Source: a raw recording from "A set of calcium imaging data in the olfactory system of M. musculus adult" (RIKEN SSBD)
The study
The authors use in vivo two-photon GCaMP imaging at several levels of the adult mouse olfactory system (sensory neurons, their axon terminals, mitral/tufted cells) to compare activity during nasal airflow and during odors at several dilutions.

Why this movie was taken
It is one full-field odor recording of many. A tracheotomized mouse gets artificial sniffing (one cycle per 0.6 s, inferred) and guaiacol 1:1000 (dilution inferred from the file name). GCaMP3, brighter when calcium rises, is in mitral/tufted cells, probably dendrites in olfactory bulb glomeruli (inferred). Both panels show the same 509 x 509 µm field. Left: gray fluorescence. Right: dF/F against the mean of 48-53 s; black no change, red +30%, yellow +80%, white +150% or more, blue -25%, cyan -50%. 88 frames, 0.429 s apart, cover 39.9 to 77.3 s of an 81 s recording. Odor times are not recorded; onset near 55 s is inferred from signal timing in sampled trials of the series, and offset is unknown. Frames are 3-frame running means, without motion or bleaching correction; detector offset is not subtracted. Single sniffs are not resolved, and flicker or banding may be aliasing.

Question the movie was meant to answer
Does calcium signal change across this field around the time of guaiacol delivery and, if so, where, when and in which direction?

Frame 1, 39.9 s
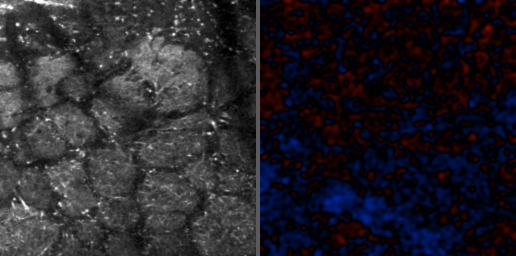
This is the surface of a living mouse's olfactory bulb, where mitral and tufted cells, the bulb's output neurons, probably send their apical dendrites into glomeruli. The GCaMP3 neuropil forms rounded territories tens of micrometres across or larger, with branching processes inside some of them. Darker seams separate them, probably occupied by unlabelled periglomerular cells, glia and vessels. From other work, each glomerulus collects axons from sensory neurons expressing one odorant receptor. Those axons excite the tufts with glutamate, while local interneurons inhibit both axon terminals and tufts, so an odor can raise calcium in some glomeruli and lower it in others. Airflow alone can also drive sensory neurons, which are mechanosensitive, so artificial sniffing may already keep the tufts active. Guaiacol will test how odor input changes that ongoing activity.

The odor has probably not arrived yet, and the network looks close to its resting, airflow-driven state. Most glomeruli differ from the later reference period only by fine-grained noise. A small group in the lower half sits modestly below it, which suggests that their tuft calcium varies before odor. Undersampled sniff rhythm or slight tissue movement could also produce this, so it is not evidence of odor inhibition. Resting brightness partly reflects GCaMP3 expression and dendrite density, so the brighter glomeruli need not be more active.

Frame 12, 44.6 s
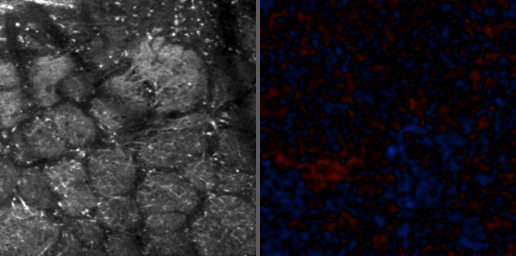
Before the inferred odor onset, tuft calcium in one glomerulus rises and falls repeatedly, while most of the field stays near its reference level. The upper part of a branch-rich territory, left of center in the lower half, is up about +10% at 40.3-40.8 s, returns near reference at 41.6 s, is up again around 42.0-42.5 and 43.8 s, and is half that by 44.6 s. At 43.8 s a small glomerulus below and to its right also rises briefly. The earlier dip lay mainly in the lower part of the territory and was transient too. Because the upper and lower parts vary separately, they are probably two glomeruli.

The signal fills the upper glomerulus, so its mitral/tufted dendrites probably fluctuate together, perhaps driven by shared airflow-evoked sensory input and dendritic coupling or glutamate spillover. The rises come roughly 1.5 s apart, the spacing that a 0.6 s sniff would leave at this frame interval, so the tufts may be following every sniff. Frame averaging would then shrink each rise, and spread between glomeruli cannot be read. Guaiacol responses will need to exceed this fluctuation or outlast it.

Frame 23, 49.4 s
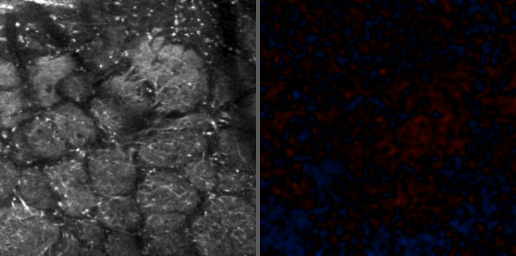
Before the inferred odor onset, the spontaneous or airflow-driven fluctuation appears in more glomeruli, which do not all rise together. At 45.5 s the branch-rich glomerulus is up again, along with a large one in the lower left corner. By 46.3 s both have subsided, while a small glomerulus beneath a larger oval, branched one rises to about +10% across its whole extent. It keeps that level at 46.8 and 47.2 s and is back near reference at 47.6 s. Three equal frames are what one burst lasting no longer than a single original frame would leave after frame averaging, so its tuft probably rose about three times as far, for less than half a second. Several lower glomeruli then sit slightly below reference. The large lower right glomerulus rises modestly at 48.5 s and is back near reference by 49.4 s, leaving only a faint, broad rise near the center.

The small glomerulus's sharp limits favor shared drive to its own tuft, or a burst of its own cells, over tissue movement. Neighbors probably differ in airflow input and local inhibition, though line-by-line sampling of sniffing could also offset their timing. The dips are too brief to show lateral inhibition. Guaiacol's effect must therefore be judged against this larger baseline variation.

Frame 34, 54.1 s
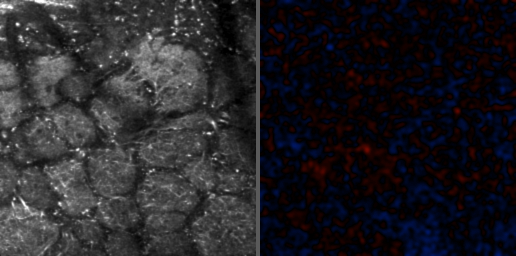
The output-neuron tufts are still at their airflow-driven baseline, with no sustained guaiacol response by 54.1 s. The broad central rise at 49.4 s is gone by 50.2 s. Weak rises and dips then move between glomeruli, mostly in the lower half. The clearest is a small glomerulus at the lower edge, which sits just under +10% from 52.8 to 53.7 s and is back near reference by 54.1 s, again as one brief event would look after frame averaging. The branch-rich glomerulus and the top of its right-hand neighbor are then slightly up, while small glomeruli near the lower edge dip. These changes resemble the earlier fluctuation, so the last rise cannot be called an odor onset.

Most of this interval defines the reference, so its average must sit near zero; the quieter map does not show that activity has settled. The glomeruli and their branches hold position, so no tissue shift is apparent. Over the whole baseline, a weak 1.5 s fluctuation in the lower field changes phase down the field by the amount expected if each scan line samples a 0.6 s rhythm slightly later than the line above. Part of the baseline therefore probably follows each artificial sniff, as expected of airflow-driven sensory input, while the isolated single-glomerulus bursts need not.

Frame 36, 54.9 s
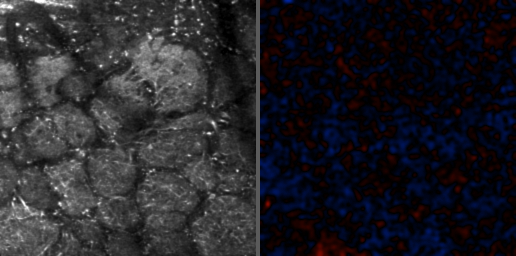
The output-neuron tufts still show no guaiacol response that can be told apart from baseline, although the inferred onset is now close. At 54.5 s the branch-rich glomerulus and its right-hand neighbor remain modestly up, joined by part of the large lower left glomerulus, but by 54.9 s the first two have fallen back to or just below reference. A small territory at the lower edge, just right of that large glomerulus, then rises instead. Its tufts may be receiving the first odor-driven glutamate, but the rise is no larger than earlier fluctuations and must persist to count.

A tiny spot near the bright processes at the left edge stays up at 54.5 and 54.9 s. It is far smaller than a glomerulus, so it could be calcium in one process or slight movement of a bright structure. The faint, diffuse dip across many left-hand glomeruli is too weak to indicate inhibition. Frame averaging would also blur an abrupt onset.

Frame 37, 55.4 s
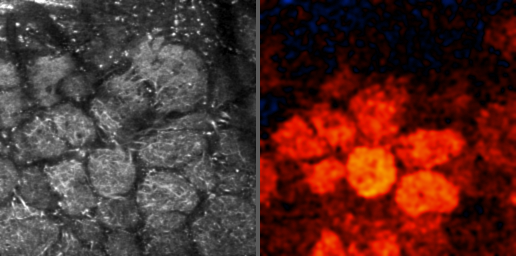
Guaiacol has very probably reached the nose: several glomeruli switch on together, in a step far larger than any baseline fluctuation. The round glomerulus below center responds most, at roughly +50%, followed by the oval one to its lower right. Neighbors around them reach about +30-40%, including the upper part of the branch-rich territory. Sensory axons carrying guaiacol-sensitive receptors are probably releasing glutamate onto these tufts, with calcium entering through NMDA receptors and voltage-gated channels.

The response fills whole glomeruli and stops at their seams, as expected if each tuft follows its own receptor input. The large bright glomerulus at upper right barely changes, so dense GCaMP3 alone does not predict a response. Faint dips in the upper field are too weak to show inhibition.

The small lower-edge territory that was slightly up at 54.9 s now exceeds +30%. Its earlier rise was within baseline range; if it was odor-driven, the last-scanned lines may simply have caught the start of the same response, so it need not have led the others. Because of the running mean, the true onset is probably steeper than it looks, and the order among glomeruli is unresolved.

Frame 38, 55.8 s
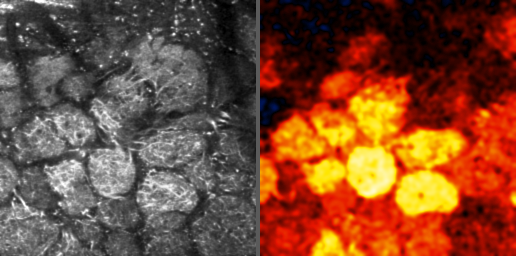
Guaiacol drive to the output-neuron tufts is building quickly: dF/F roughly doubles in the strongest responders within one frame. The round glomerulus exceeds +100%, the oval one nears that, and their active neighbors reach about +50-80%. Because this ranking is largely kept, each glomerulus probably has its own strength of receptor input. The three-frame mean could turn a single abrupt jump into this two-step climb, so the true rise time remains unknown.

Weaker territories now join, including a small glomerulus above the main cluster, several along the right side and the small one beneath the oval, at roughly +20-40%. Less sensitive receptors may be starting to drive them, though out-of-focus light or excitation relayed by local circuits could add to the diffuse part. The large upper right and lower right glomeruli remain comparatively quiet.

The branch-rich territory responds strongly only in its upper part, at about +80% against +35% below a sharp limit, which supports two separate glomeruli. The faint upper-field dips have mostly gone, which weakens any case for inhibition there.

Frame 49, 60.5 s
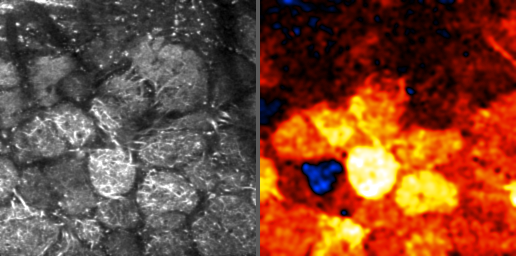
The guaiacol response now splits into sustained excitation, fast-fading excitation and, in one glomerulus, excitation that reverses into suppression. Most responders peak near 56.2-57 s, with the round glomerulus holding about +145%, then sag slowly; it is still above +130% at 60.5 s. Others adapt much faster: a territory on the right side falls from about +110% to +40%, and the weaker ones above the cluster lose half or more by 57.5 s. The small glomerulus beneath the oval reaches about +40% at 56.2 s and drops below +20% by 57.1 s while the oval stays high, so its own tuft was briefly driven; it is back near +35% at 60.5 s.

The upper branch-rich glomerulus reaches nearly +120% at 56.2 s, falls to about +25% by 58.0 s, crosses reference near 58.8 s and sits at about -10 to -15% from 59.7 s. Its bright branches fade while neighbors keep their shape and signal, so tissue movement is unlikely. The tissue just below stays raised, supporting two separate glomeruli.

The fall, probably slowed by GCaMP3 decay and averaging, suggests drive was cut off. Periglomerular or short-axon cells may inhibit its tufts or sensory terminals. Its sensory neurons may instead enter depolarization block or its terminals run down, removing even airflow-driven input; in other bulb recordings, calcium suppression in mitral/tufted cells nearly always came with reduced glutamate input (PMC8059884). Its baseline fluctuation suggests it had ongoing activity to lose.

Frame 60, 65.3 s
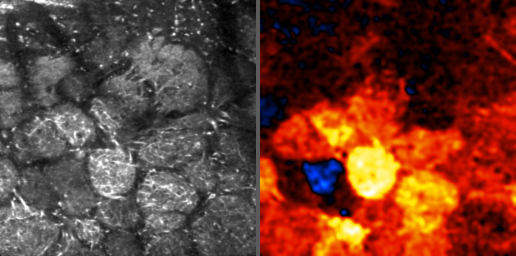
The guaiacol response is slowly adapting, but it still looks different in each glomerulus. The round glomerulus eases from about +130% to just over +100%, and most neighbors sag with it, perhaps through sensory-neuron adaptation, terminal depression or feedback inhibition. Falling odor concentration could add to this. The oval glomerulus flickers as it declines, at the 1.5 s spacing expected from undersampled 0.6 s sniffs, so its tufts probably still follow each sniff.

The small glomerulus just below the oval one switches on a second time. It dips to about +20% at 61.8 s, then climbs over three seconds to about +70% at 64.8 s, and its branches brighten. Because it already answered briefly at odor onset, this is not slow odor arrival; release from local inhibition, slowly building excitation, or a burst shared among its tufted cells fits better. It also burst once before odor, which favors cells ready to fire together. Meanwhile the large lower right glomerulus sinks from about +30% to +15%, so the change is not global.

The suppressed upper branch-rich glomerulus stays down and deepens slightly, to about -18%, which favors maintained inhibition or lost drive over a brief undershoot. The left-edge territory stays within a few percent of reference, too little to call suppression.

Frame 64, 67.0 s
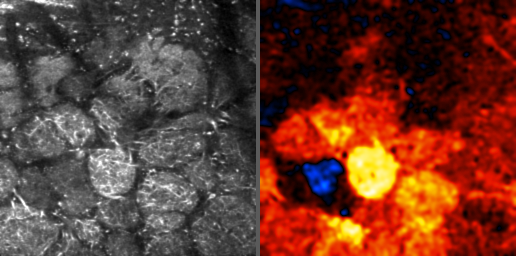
The guaiacol response is a slowly adapting plateau, with no abrupt collapse that would mark odor offset. The round glomerulus holds near +100%, while the right lobe of the paired glomerulus above it and the elongated glomerulus to its upper right sag slightly. Their receptor input or release from sensory terminals is probably weakening, although feedback inhibition could do the same, and part of the small change is the flicker left by undersampled sniffs. The small glomerulus below the oval one remains at about +60-65%, so its second rise has lasted more than two seconds and was not just sniff flicker.

Suppression stays confined to the upper branch-rich glomerulus, steady at about -17%, while its active neighbors on every side remain raised. One bulb-wide inhibitory signal cannot easily explain so local an effect; local inhibition or lost sensory drive to this glomerulus alone is more likely. The left-edge territory differs from reference by only a few percent, within its baseline variation, so it gives no second example.

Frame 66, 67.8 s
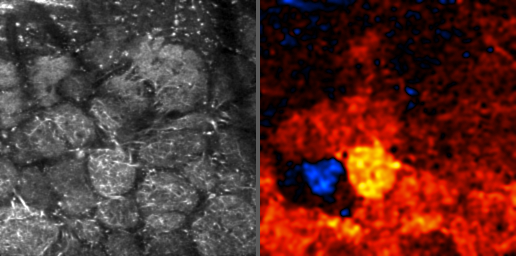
Guaiacol-driven excitation is now falling in many glomeruli together, far faster than the earlier adaptation, so the odor is probably leaving the nose. Between 67.0 and 67.8 s, the round glomerulus drops from about +100% to +65%, the oval one from roughly +60% to +30%, and the elongated one from nearly +40% to +10%. The small glomerulus below the oval also declines. The right lobe of the paired glomerulus loses most of its lead over the left, consistent with receptor-specific drive weakening. Less glutamate release would let tuft calcium clear, with GCaMP3 decay and frame averaging slowing the visible fall. A dip in the undersampled sniff rhythm remains possible until the loss lasts.

The decline is uneven: the large lower left glomerulus holds and the lower right one edges up, arguing against a whole-field brightness change. A single process at the right border of the round glomerulus also climbs, from about +80% to +95%, so one cell may be gaining calcium as its surroundings lose it. The suppressed glomerulus shows no rebound; it deepens to about -20%, so its inhibition or lost drive outlasts this initial decline.

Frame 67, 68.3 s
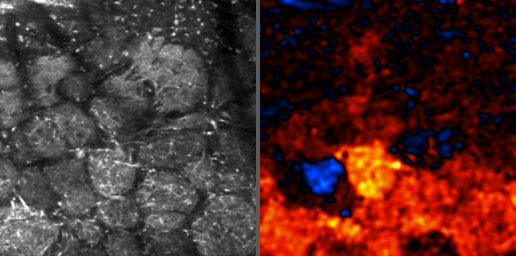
Guaiacol-driven excitation keeps falling, and one glomerulus has now gone from excited to slightly below its pre-odor level. The elongated glomerulus, upper right of the round one, was near +10% at 67.8 s and is now patchily, weakly below reference. Its tufts have probably lost glutamate input while local inhibition recruited during the odor persists, or its sensory terminals are depressed and no longer pass even airflow drive. The undershoot is shallow and one frame old, so it must last.

The paired glomerulus falls to about +10% in its left lobe and nearly to reference in its right, and the round one slips to roughly +55%, more slowly than just before. They thus clear at different rates, perhaps reflecting receptor affinity. The oval, the small glomerulus below it and the large lower ones hold between about +25% and +45%. That split could come from sniff timing across scan lines, but the round and elongated glomeruli partly share lines and still differ. The process at the right border of the round glomerulus now exceeds +100%, which strengthens the case that its cell is excited as the odor leaves. The suppressed glomerulus, at about -22%, is still without rebound.

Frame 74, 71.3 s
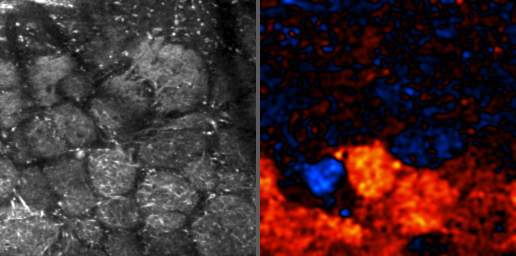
The bulb's output neurons are moving into a slow, glomerulus-specific recovery. The fast fall has given way to lingering excitation in some tufts and a lasting undershoot in others. The elongated glomerulus stays below reference throughout and by 71.3 s is down about 5% across almost its whole territory, so its undershoot is real. A single process inside it stays near +20% until 70.4 s, then drops to reference. The process at the right border of the round glomerulus peaks near +115% at 69.5 s and falls at the same time, from 70.4 to 71.3 s. Each is probably one cell's dendrite, perhaps of the same cell, discharging after its neighbors have stopped; calcium is therefore not uniform among the cells here.

The round glomerulus sags only to about +45%, and the large lower right one fades to roughly +10%, while the oval one holds. The small glomerulus below the oval flares to about +75% near 70.0-70.4 s, then falls back to +50%. Because neighbors do not follow, this is probably a burst shared by its own tufted cells. The one beneath it at the lower edge, excited during guaiacol, falls to reference. Residual odor or slow calcium clearance could sustain the rest. The paired glomerulus is near reference, and the suppressed glomerulus still shows no rebound.

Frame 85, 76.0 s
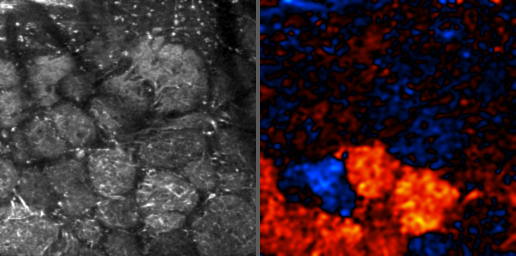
The output neurons are not returning uniformly to baseline: some tufts stay excited while suppression spreads to others. The small glomerulus below the oval flares again, to roughly +80% at 73.4-74.3 s, then drops to about +55% by 75.2 s. Coming about 4 s after its last flare, this supports bursting shared by its own cells; in slices, exciting one external tufted cell can occasionally set off a long-lasting depolarization of the whole glomerulus (PMC8664379). A 0.6 s sniff would alias to about 1.5 s, so aliasing alone fits poorly, though two post-odor flares do not prove a rhythm.

The round glomerulus sags to about +35%, while the oval one edges up, so odor washout alone cannot explain both. The large lower right glomerulus reaches reference, yet a short process at its upper border climbs from below +10% to about +17%, probably calcium in one dendrite, although slow drift could add a few percent there.

Suppression now includes tissue left of and below the upper branch-rich glomerulus, and the lower-edge glomerulus beneath the flaring one, each at about -5 to -10%. The unresponsive upper right glomerulus stays at reference, so bleaching is an unlikely cause. Local inhibition or fading residual drive could unmask these dips. The elongated glomerulus stays down, without rebound.

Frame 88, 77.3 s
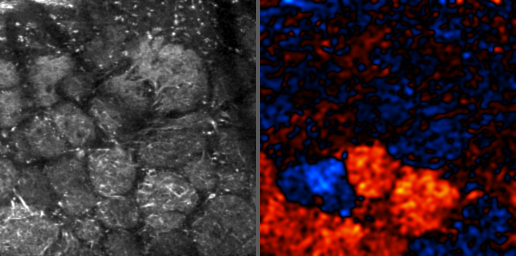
The output neurons end the recording still divided between lingering excitation and suppression, more than 20 s after the inferred odor onset. The small glomerulus below the oval falls from about +55% to +30% while the oval one holds, so its tufts again lose calcium independently. No third post-odor flare appears by 77.3 s, but the movie stops too soon to test a rhythm.

The large lower right glomerulus, excited during guaiacol, now dips weakly, to about -5%, across more of its right side. Fading input combined with lasting local inhibition or terminal depression could take it below baseline. Bleaching is a poor explanation, because the unresponsive upper right glomerulus is still at reference. The process at the upper border stays raised, and so probably reports its own cell's calcium.

The round glomerulus eases to about +30%, while the upper branch-rich one, at about -24%, and the elongated one stay down without rebound. Guaiacol therefore probably left glomerulus-specific changes, mostly in the lower half and in both directions; without the recorded offset, residual odor cannot be separated from persistent circuit activity.

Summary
Mitral and tufted cells, the olfactory bulb's output neurons, probably send the labelled dendrites into these glomeruli. From other work, each glomerulus receives sensory axons expressing one odorant receptor, and local interneurons shape its response. From 39.9 to 54.9 s, tuft calcium fluctuated modestly and mostly glomerulus by glomerulus, partly in step with the artificial sniff. Many glomeruli rose together at 55.4 s. Excitation peaked near 56.2-57 s, at about +145% in the round glomerulus, then sagged at different rates. The upper branch-rich glomerulus reversed from nearly +120% to about -14% by 60.5 s, deepened to -22% as the odor left, and never recovered. A small glomerulus below the oval one answered briefly at onset, sank, then rose again to about +70% near 64.8 s. Excitation fell quickly in many glomeruli from 67.0 to 68.3 s, probably as odor left. The elongated glomerulus then dropped slightly below reference and a lower-edge one followed, while others stayed raised. At 77.3 s, excitation and suppression still coexisted, so recovery depended on the glomerulus and not only on odor clearance.

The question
Yes, calcium changes strongly, in both directions. The movie answers where, when and in which direction clearly for the signal, but only partly for guaiacol as its cause. Against the near-baseline field at 54.9 s, most middle and lower glomeruli rise from 55.4 s, while the large upper right one barely changes. The frame at 60.5 s shows the round glomerulus strongly excited beside the suppressed branch-rich one, and 68.3 and 77.3 s show the decline, new weaker suppression and lingering excitation. The size, sharp limits and opposite signs of these changes argue against movement or bleaching. Two further guaiacol recordings of this field show the same onset, map and suppressed glomerulus, so the pattern is repeatable. Odor times are unrecorded and there is no blank, so causation is not proven.

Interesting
1. The upper branch-rich glomerulus switches from excitation to lasting suppression. Its sensory axons may have lost drive through depolarization block or terminal depression, or interneurons may inhibit its tufts. In other mice, suppressed mitral/tufted calcium nearly always came with reduced glutamate input (PMC8059884), whereas modelling with imaging favors inhibition between glomeruli (PMC11908152). The reversal is near certain and repeats; the cause is open. Imaging axons and tufts together, across guaiacol dilutions and with local GABA receptor block, would separate these.

2. The small glomerulus below the oval one bursts once before odor, answers briefly at onset, rises again nine seconds later and flares near 70.0-70.4 and 73.4-74.3 s. Its own tufted or mitral cells may burst together. The early dip and later rise repeat in the other two recordings, but flare times differ, so a fixed rhythm is unlikely. Faster imaging with recorded sniffs and glutamate receptor block would test it.

3. As the odor leaves, a process at the right border of the round glomerulus climbs from about +80% to +115% by 69.5 s, and one inside the elongated glomerulus stays raised until 70.4 s; both then fall together while the surrounding tufts are already down. Both repeat in the other recordings, which argues against movement. They may belong to one cell excited at odor offset. Confidence is fairly high for the event, low for its source. Sparse labelling would trace it.

